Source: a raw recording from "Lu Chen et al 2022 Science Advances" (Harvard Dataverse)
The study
The authors recorded calcium signals and behaviour in head-fixed mice given air, heat or von Frey filament stimuli to the face, with full whiskers or no whiskers. Six mice had miniscope imaging; another 18 sessions used fibre photometry. Their code scores stimuli, whisking and wiping.

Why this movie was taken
It is one excerpt from that collection, not chosen for its content. Mouse c2h2 (C57, awake, on a wheel, whiskers trimmed off) expresses the calcium indicator GCaMP6f (synapsin promoter) in layer 2/3 of barrel cortex, around the C2 barrel. A 0.4 g von Frey filament was poked by hand at the whisker pad (noxious, under 1 s, every 20-30 s); exact times were not deposited. Large left: smoothed local dF/F, brighter = more calcium (black = each pixel's 30th percentile, white = +9.5%), broad background changes subtracted; vessel outlines can come from motion or blood volume. Top right: raw fluorescence, half size. Bottom right: behaviour camera; the tool or a fingertip may enter. 160 frames, 0.2 s each (mean of 4), 117.0-149.0 s of a 35-min recording. Brain panels are rigidly motion-corrected. Whisk cycles are not resolved, sub-second lags between camera and brain are unreliable, pixel size is unknown.

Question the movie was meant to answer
Does calcium activity in barrel cortex change with facial pokes or the mouse's movements, and if so where and when?

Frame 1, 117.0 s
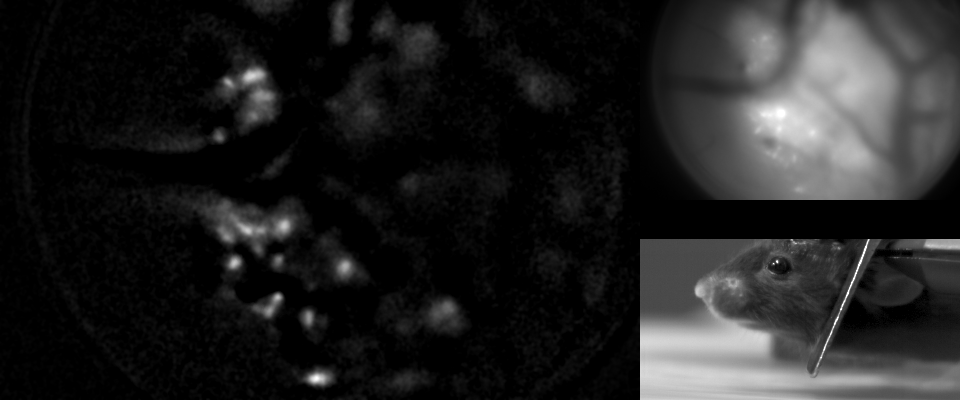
The system is layer 2/3 of barrel cortex in an awake mouse, where excitatory and inhibitory neurons process touch from the face. Trigeminal afferents from the whisker pad relay through brainstem and thalamus to the opposite cortex, mainly to layer 4, which drives layer 2/3. Whisking, running and arousal also modulate these cells. When they spike, calcium enters and GCaMP6f brightens, then fades over several hundred milliseconds or more, so the signal trails the spiking. With the whiskers trimmed, a filament poke should act mainly through skin and follicle afferents, including nociceptors, and any response must be separated from the mouse's own movement.

At this moment activity is sparse and patchy: two groups of neurons on either side of a large vessel branch stand above their own low baseline, with compact spots, probably single somata or a few overlapping cells, set in haze that is likely neuropil or out-of-focus cells. The tissue across the vessels is bright in raw fluorescence yet shows only faint, diffuse dF/F, so strong baseline fluorescence there does not mean strong activity. The mouse's eye is open and no paw is at its face. A rod crosses behind the cheek, with no visible contact at the whisker pad, so this pattern is probably ongoing activity, although one frame cannot exclude an earlier poke or movement.

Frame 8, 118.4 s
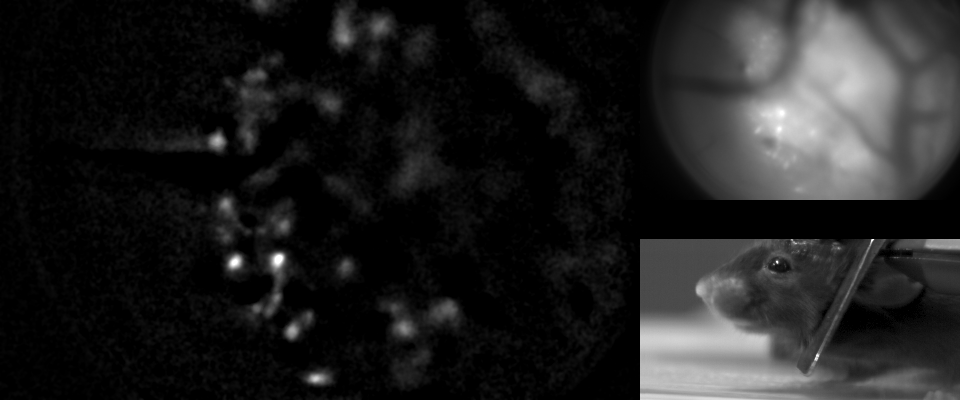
Activity is passing from one set of layer 2/3 neurons to another while the mouse blinks and steps, rather than rising across the local signal. The cluster above the large vessel branch and the arc of tissue below it dim progressively over about 1.4 s, as expected if their spiking has slowed and calcium is being pumped out while GCaMP6f releases it. Over the same period, two compact spots below the arc brighten, one slightly before the other, as do a spot at the upper vessel margin and small groups farther away. These are probably somata that have fired more. Neighbours changing in opposite directions argues against a single movement or blood-volume artefact, although the streaks along the vessel may still be one.

The eyelids narrow for one frame at 117.2 s as the ear blurs, and the limbs then sweep beneath the chest, strongly at 117.4-117.6 s and again at 118.4 s, so the mouse is probably stepping. No hand or filament is at the face, and the rod only tilts behind the cheek. Blinks and ear movements thus occur here without a visible poke, and movement-related or ongoing activity remains likelier than a touch response.

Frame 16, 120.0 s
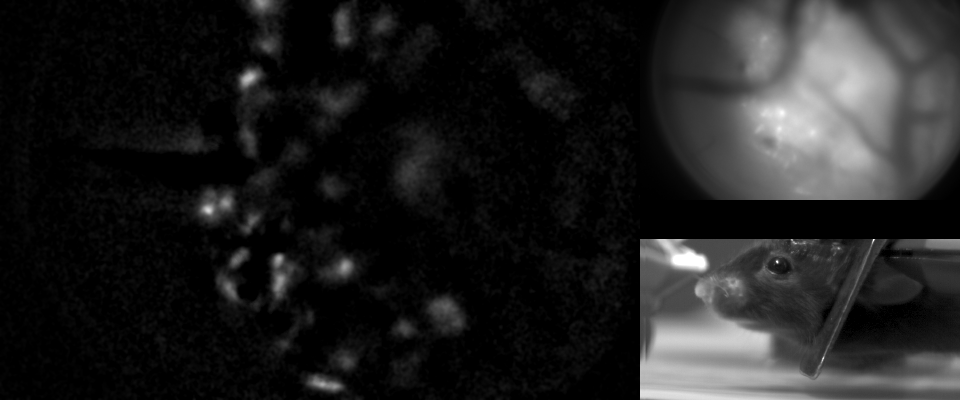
Activity keeps passing between small groups of layer 2/3 neurons as the von Frey filament reaches the whisker pad. The two compact spots below the arc fade over roughly a second, leaving crescents around a dark gap. A pair just below the large vessel starts to brighten at 118.8 s and peaks near 119.4 s. At 119.0 s the fingertip and the thin filament ahead of it are still clear of the face, so this rise probably began without contact by this approach and more likely reflects ongoing activity, arousal or movement, although camera timing is approximate.

From 119.4 s the filament crosses the snout in line with the fingertip, and by 119.8-120.0 s its tip rests over the whisker pad. A single view cannot show the force, but contact is likely. The limbs move less than before and the eye stays open, so the touch, if it is one, has not yet produced a flinch. One spot in the upper cluster roughly doubles between 119.4 and 120.0 s, just as the filament settles. It could therefore be touch-evoked, although the same spot also rose and fell around 118.8 s without contact. Slight displacement of some spots and the crescents may partly come from residual tissue motion.

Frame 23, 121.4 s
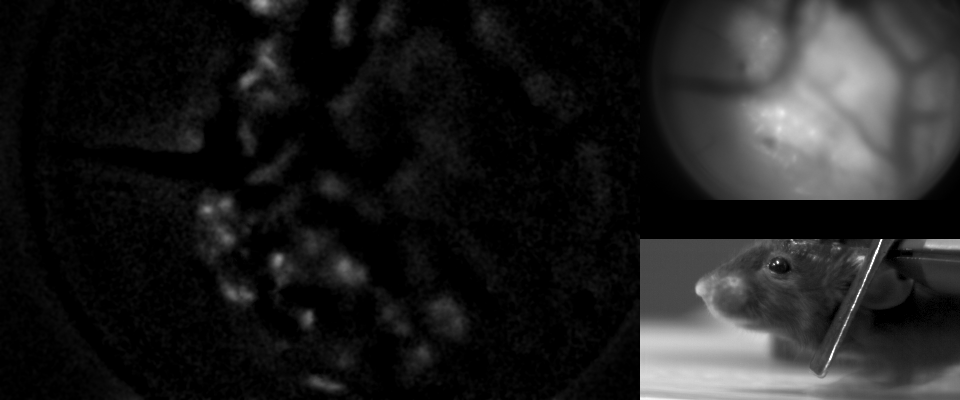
The mouse reacts to what is very probably the poke: with the filament still over the pad at 120.2 s, the eyelids narrow from 120.4 to 120.8 s, the whisker-pad and cheek fur blur, and the ear shifts. At 120.8 s the filament streaks across the lower snout as the hand withdraws. By 121.0 s the eye is open again and the hand almost gone. This looks like a blink and flinch, known to be driven by trigeminal brainstem circuits without needing cortex. The limbs then sweep strongly at 121.2-121.4 s, probably stepping, with no paw wipe.

Layer 2/3 gives only a sparse local answer. One compact spot below the arc roughly triples between 120.2 and 120.6 s, while diffuse patches across the vessels fade by 121.0 s. At 121.2-121.4 s, tissue beneath the pair near the large vessel and along the lower arc brightens, as the upper cluster changes shape. These later signals could be sensory, movement- or arousal-related. Because the local map removes broad changes, it cannot exclude a field-wide response, but raw fluorescence of the whole field falls, by about 5% between 120.2 and 121.0 s. A fall shared by cells, dim tissue and vessels fits defocus or increased blood absorption at least as well as reduced calcium. A rim at the field edge and softer raw spots also point to motion.

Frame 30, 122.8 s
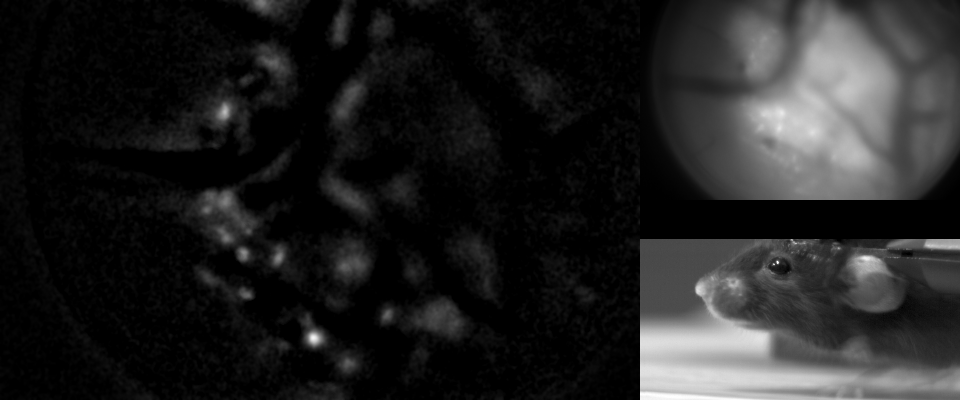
The mouse blinks briefly again and keeps stepping, while layer 2/3 adds activity in only a few cells. The eyelids narrow at 121.6 s for about one frame and are open by 122.0 s, when the rod is leaving. The lower chest and limb region blurs, most at 122.0 s, and a forepaw shows beneath the chest at 122.8 s, well away from the face, so this is not wiping.

Below the arc, one compact source brightens from 121.8 s, peaks around 122.4-122.6 s and is still strong at 122.8 s. It lies just beside the spot that rose earlier and neighbouring spots do not shift equally, so it is probably another soma firing repeatedly. Its rise, over a second after the flinch and close to the second blink and the body movement, fits ongoing or movement-related drive better than a direct poke response.

A spot in the upper cluster also brightens by 122.8 s, but bands along vessel edges and a transient field rim around 122.4 s suggest brain motion, leaving that change less certain.

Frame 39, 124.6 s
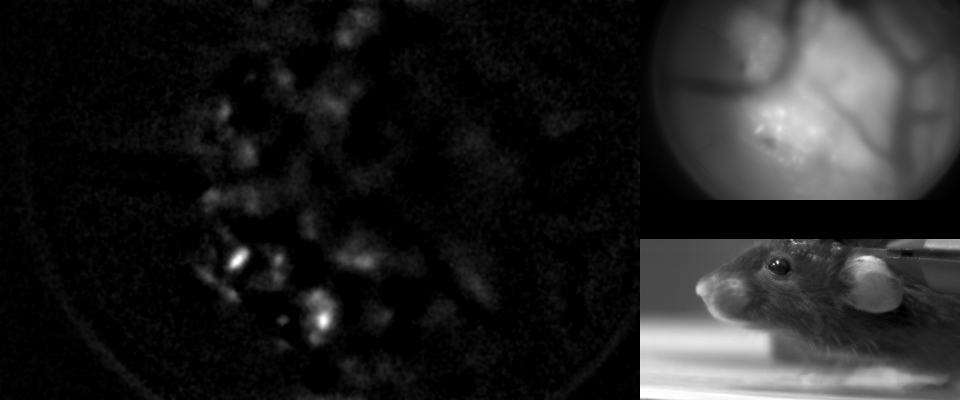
Activity below the large vessel passes to new layer 2/3 neurons as the mouse's limbs slow and then pick up again. The compact source that peaked earlier fades in place, steadily, to about a third of its peak by 124.6 s. Next to it another source brightens from 123.8-124.0 s and is strong by 124.6 s, suggesting a neighbouring soma is now firing more. In the lower arc a small source peaks near 123.5 s. Another, at the left edge of this group, rises to about 124.0 s and then fades, as an elongated spot nearby begins a steep rise. The upper cluster and the arc beneath the vessel dim.

No hand or filament is near the face. Limb movement is weak from 123.2 to 124.2 s and grows by 124.6 s, so the late rises begin at or just before renewed stepping. Ongoing activity, arousal or movement are all likelier drivers than a poke, about four seconds after the flinch. However, raw spots sharpen and the vessel shadow weakens by 124.6 s. Movement may therefore have shifted focus, exaggerating the late brightening, though neighbouring spots do not share one displacement.

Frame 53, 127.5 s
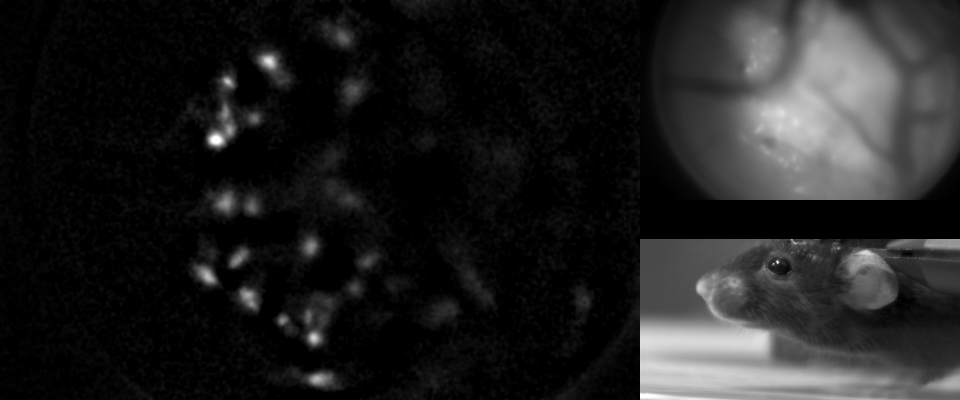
Layer 2/3 shifts from a few active neurons to many on both sides of the large vessel, about five to seven seconds after the flinch. Below the vessel, several compact sources brighten between 125.1 and 125.7 s while the previously dominant source fades; one peaks near 126.1 s. The upper cluster follows, with a chain of probable somata strengthening through 126.5 s and another source joining by 127.1-127.5 s. The elongated source dims, then partly recovers at 126.5 s, consistent with renewed firing.

No hand or filament is near the face. The ear turns and the limb and chest outline changes, so movement or arousal probably contributes, perhaps through neuromodulatory or motor inputs; ongoing activity remains possible. However, raw spots sharpen as haze gives way to points, so a focus shift may exaggerate this apparent recruitment. The staggered, opposing changes argue against focus alone, while tissue across the vessels remains mostly quiet.

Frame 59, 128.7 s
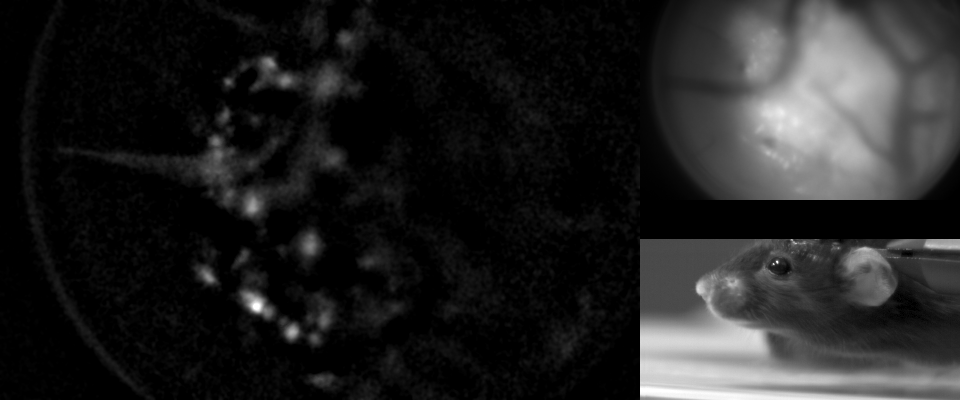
Brain movement now competes with neuronal activity as the source of the signal, while the mouse probably keeps stepping. From about 128.1 s the course of the large vessel and its branches lights up and a field rim emerges on one side, both strengthening to 128.7 s. Vessels contain no GCaMP, so this is probably tissue shifting or defocusing under the lens, perhaps with a blood-volume change. Raw spots soften too, so the gradual fading of the upper cluster cannot be read simply as reduced spiking, and the earlier apparent recruitment was probably inflated by sharper focus.

Some changes look more cell-specific. In the pair beside the vessel, one source fades as its neighbour brightens, and part of the lower arc rises steeply at 128.5-128.7 s while the elongated source dims. Renewed firing there is plausible but unproven. Limb and chest outlines change, with no hand or filament near the face, so a poke is not the cause.

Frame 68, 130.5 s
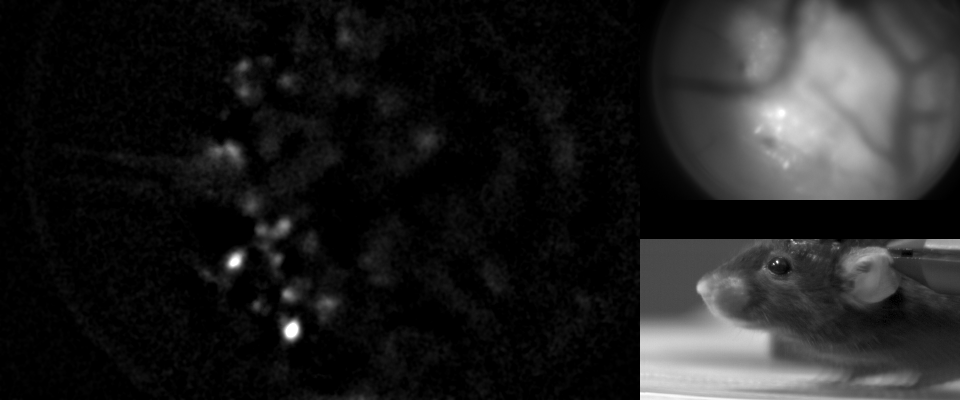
Layer 2/3 activity narrows to a few strongly active cells as the brain movement of the last note subsides. The vessel streaks and field rim fade from 129.3 s. The source that led the lower arc dims steadily, and the round source nearer the vessels follows by 130.3 s, consistent with slowed firing and calcium clearance. A spot farther along the arc, which had glowed with that source around 128.9-129.1 s and begun to fade, rises again from 129.7 s. It reaches the top of the display range by 130.1 s and stays there, probably one soma firing again before its calcium had cleared. An elongated source, probably the one seen earlier, rises steeply with it from near baseline. Smaller neighbours join, while the tissue across the vessels stays nearly flat.

The mouse is stepping: a forepaw blurs beneath the chest at 129.3 s, the paws are on the wheel but still moving at 130.3 s, and the whisker-pad fur loses texture from about 130.3 s, after the two rises began. With no hand near, movement-related drive is likelier than a poke. However, raw spots sharpen with the rise, as around 124.6 s, so repeated focus shifts during movement could mimic or exaggerate this recruitment.

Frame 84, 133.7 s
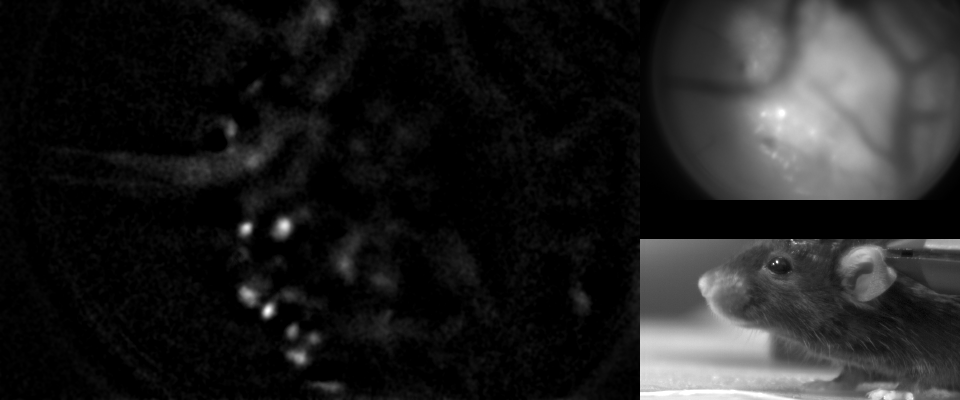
Layer 2/3 activity passes from two dominant cells to a wider set of neighbours as the mouse goes from stepping to standing nearly still. The elongated source dims first and merges into haze by 132.7 s. The dominant arc source stays at the top of the display range to about 132.5 s, then fades by half over the next second, suggesting tapering rather than abruptly stopped firing. One neighbour brightens by 132.7 s. Several along the arc rise within about half a second of that, as does one of the pair nearest the vessel, which peaks near 133.3 s as its partner climbs to 133.7 s. The far end of the arc is brightening too. These are probably different somata.

A limb blurs beneath the chest at 131.1 s, but from 132.7 s the paws stay sharp and in place. The new recruitment therefore begins as the mouse stops, weakening stepping as its sole driver; a change of posture remains possible. No hand or filament contact is visible.

Vessel streaks strengthen from 133.1 s, raw spots sharpen, and the upper cluster collapses to a crescent around a dark gap, so defocus or a blood-volume change probably shapes part of this, although the sources change at different times.

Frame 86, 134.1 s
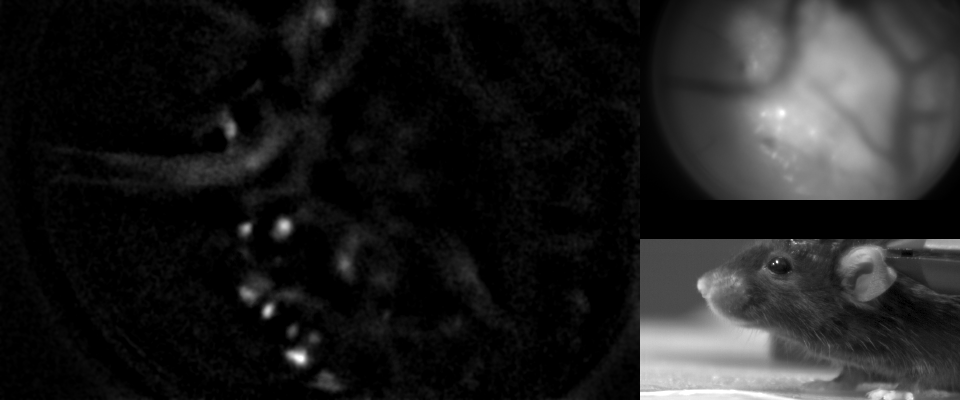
Activity within the lower arc shifts toward one end while the mouse stands with its paws still. The source at that end, already recruited by 133.7 s, brightens steadily to 134.1 s, while its neighbours along the arc and the pair nearer the vessel dim. This fits one soma, or a few overlapping ones, firing more as adjacent cells slow and clear calcium. With no stepping visible, ongoing or arousal-related drive is plausible.

The backdrop brightens abruptly at 133.9 s and darkens again by 134.1 s, probably because the experimenter or something pale passes behind the mouse. The eye stays open, the snout barely changes and nothing touches the face, so this is at most a visual or arousal cue. Cells do not rise together with it.

The large vessel is outlined more brightly the longer the mouse stands, while raw fluorescence of the whole field has slipped by about 4% since the paws stopped. The tissue stays well aligned in plane, so the outline probably reflects a small focus shift or vessels narrowing at rest; in other mice locomotion dilates cortical arteries (PMC7556878). The field-wide decline may be the same effect or a loss of neuropil calcium. The fading patch across the vessels and the altered upper crescent are therefore uncertain as neuronal changes.

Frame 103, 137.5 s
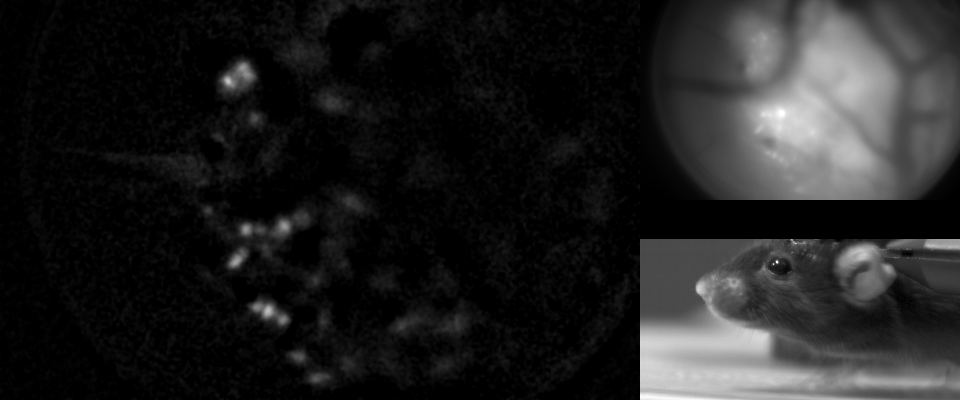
Layer 2/3 activity runs down while the mouse stands and is rebuilt when it starts to run. From 134.1 to 135.3 s the arc-end source, its neighbours and the pair near the vessel fade smoothly with no strong new recruit, and raw fluorescence of the whole field falls to its lowest of the stance at 134.7 s. The paws are still then; a limb blurs beneath the chest by 135.3 s and the trunk and ear change shape. As movement begins, the whole field regains about 6% within 0.8 s. This could be neuropil calcium rising with running, as layer 2/3 cells of barrel cortex often do (PMC6565743), but running also moves the brain and changes blood absorption.

Individual sources follow in turn. In the pair beside the vessel, one surges from 135.5 s to peak at 135.9 s, and its neighbour is stronger by 136.9 s, while a source just below them rises from about 136.1 s. A short row in the arc follows by 137.5 s, as the arc-end source keeps fading. This staggering fits separate somata firing. With no hand or filament near, locomotion and the arousal that accompanies it are likelier drivers than a poke. The upper cluster's return from 135.7 s is less certain, because it fills its dark gap as the vessel streak fades and raw spots sharpen.

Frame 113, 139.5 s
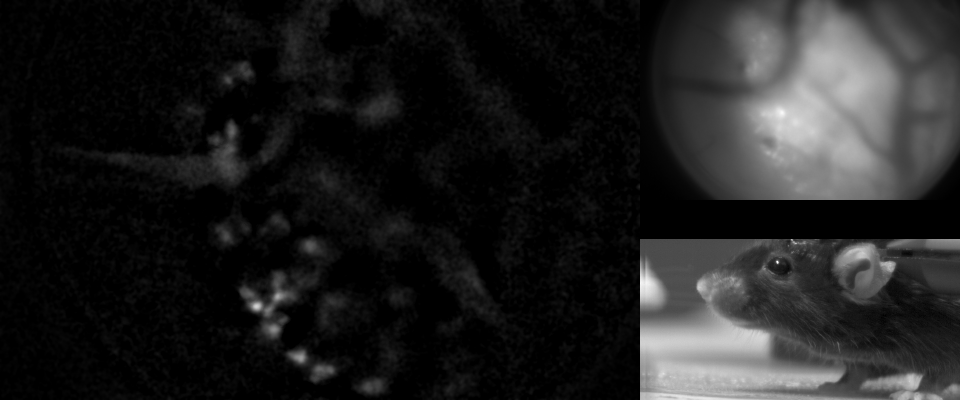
Layer 2/3 activity moves away from the upper cluster and the row beside the large vessel into a different group below, as the mouse stops stepping and stands. The upper cluster and that row dim progressively. The arc's short row peaks near 137.9 s, then gives way to adjoining spots. A source between the two rows emerges at 138.1 s and peaks around 138.9-139.1 s with a curved haze beside it, probably neuropil or defocused cells. It is fading by 139.5 s. A diffuse patch across the vessels also brightens by 138.5-138.9 s and persists.

Limbs blur until 138.5 s, and the paws become distinct from 138.7-138.9 s and nearly still by 139.3 s, so the handover spans the end of the movement. The filament first shows at the edge of view at 139.3 s. By 139.5 s it sweeps just ahead of the snout with the fingertip behind it, so no contact explains these earlier rises.

As the mouse stops, raw fluorescence of the whole field falls by about 3% between 138.7 and 139.5 s, repeating the decline of the earlier stance. Meanwhile the large vessel lights up, an oblique branch follows by 139.5 s and raw spots soften, so defocus or vessel narrowing may contribute. New spots at the vessel edge at 139.5 s are therefore uncertain.

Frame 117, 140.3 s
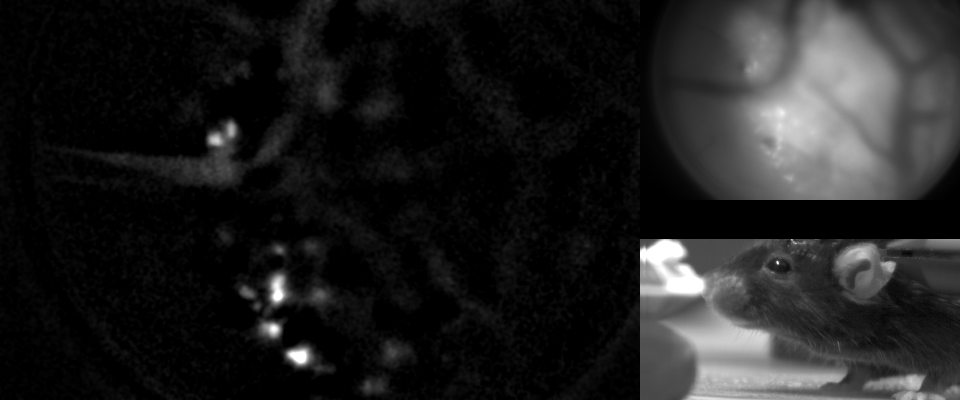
Layer 2/3 activity concentrates in a few cells as the experimenter brings the filament and then the hand to the snout. One source in the lower arc is already rising at 139.5 s and reaches the top of the display range by 140.1 s. Two compact spots at the upper vessel edge climb over the same half second, and a source higher in the lower group rises steeply at 140.1-140.3 s, while the pair below the vessel stays dark and several neighbours dim.

The filament, thin and ahead of the fingertip, is still in front of the snout at 139.5 s but overlaps the mouth line by 139.7-139.9 s. The first rises therefore begin before visible contact, favouring ongoing activity or arousal at the approach. The later ones, including the steep one at 140.1-140.3 s, could include touch, but whether the tip presses the skin is hidden by the hand and sub-second order is unreliable. The eye stays open and the paws still, with no flinch yet; the darker snout may be shadowed by the hand.

The local map removes broad changes. In the raw field the stance-related dimming bottoms near 139.9 s and only partly recovers, with no clear touch-locked rise. The vessel-edge spots now look more like somata, although sharper raw spots and a returning field rim suggest that a focus shift exaggerates the contrast.

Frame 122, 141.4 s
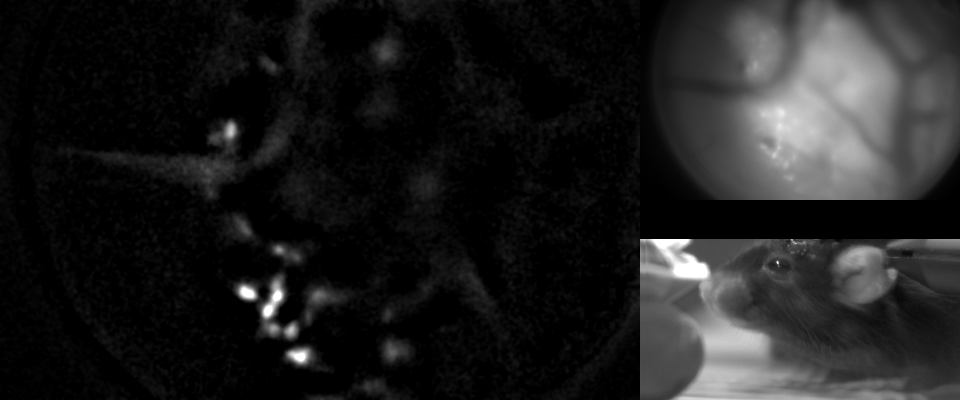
Neighbouring layer 2/3 cells in the lower group join in before the mouse flinches, while the filament probably rests on its whisker pad. A fine bright stroke, probably the filament tip, marks the pad at 140.7-141.2 s, in line with the fingertip, while the eye, ear and paws stay nearly still. Over those frames the source that rose at 140.3 s holds at the top of the display range. One adjoining source climbs from 140.7 s, another at the group's left edge from 140.9 s, and a third from 141.2 s, while one of the upper pair dims.

The flinch comes at 141.4 s, when the eyelids narrow, the ear, snout and trunk blur and the forepaw leaves its place. The reaction resembles the one near 120.5 s, about 21 s earlier, which fits the stated poke interval. Because these neighbours brighten while the body is still, stepping cannot drive them, and touch or nociceptive input is a good candidate. However, the strongest sources were rising before visible contact, and camera timing is approximate. In barrel cortex touch usually outweighs noxious drive (PMC9243138), so light contact may matter as much as pain. Raw spots sharpen at 141.2 s, so focus may exaggerate the rise. Tissue across the vessels adds only faint patches, so the mapped response is local.

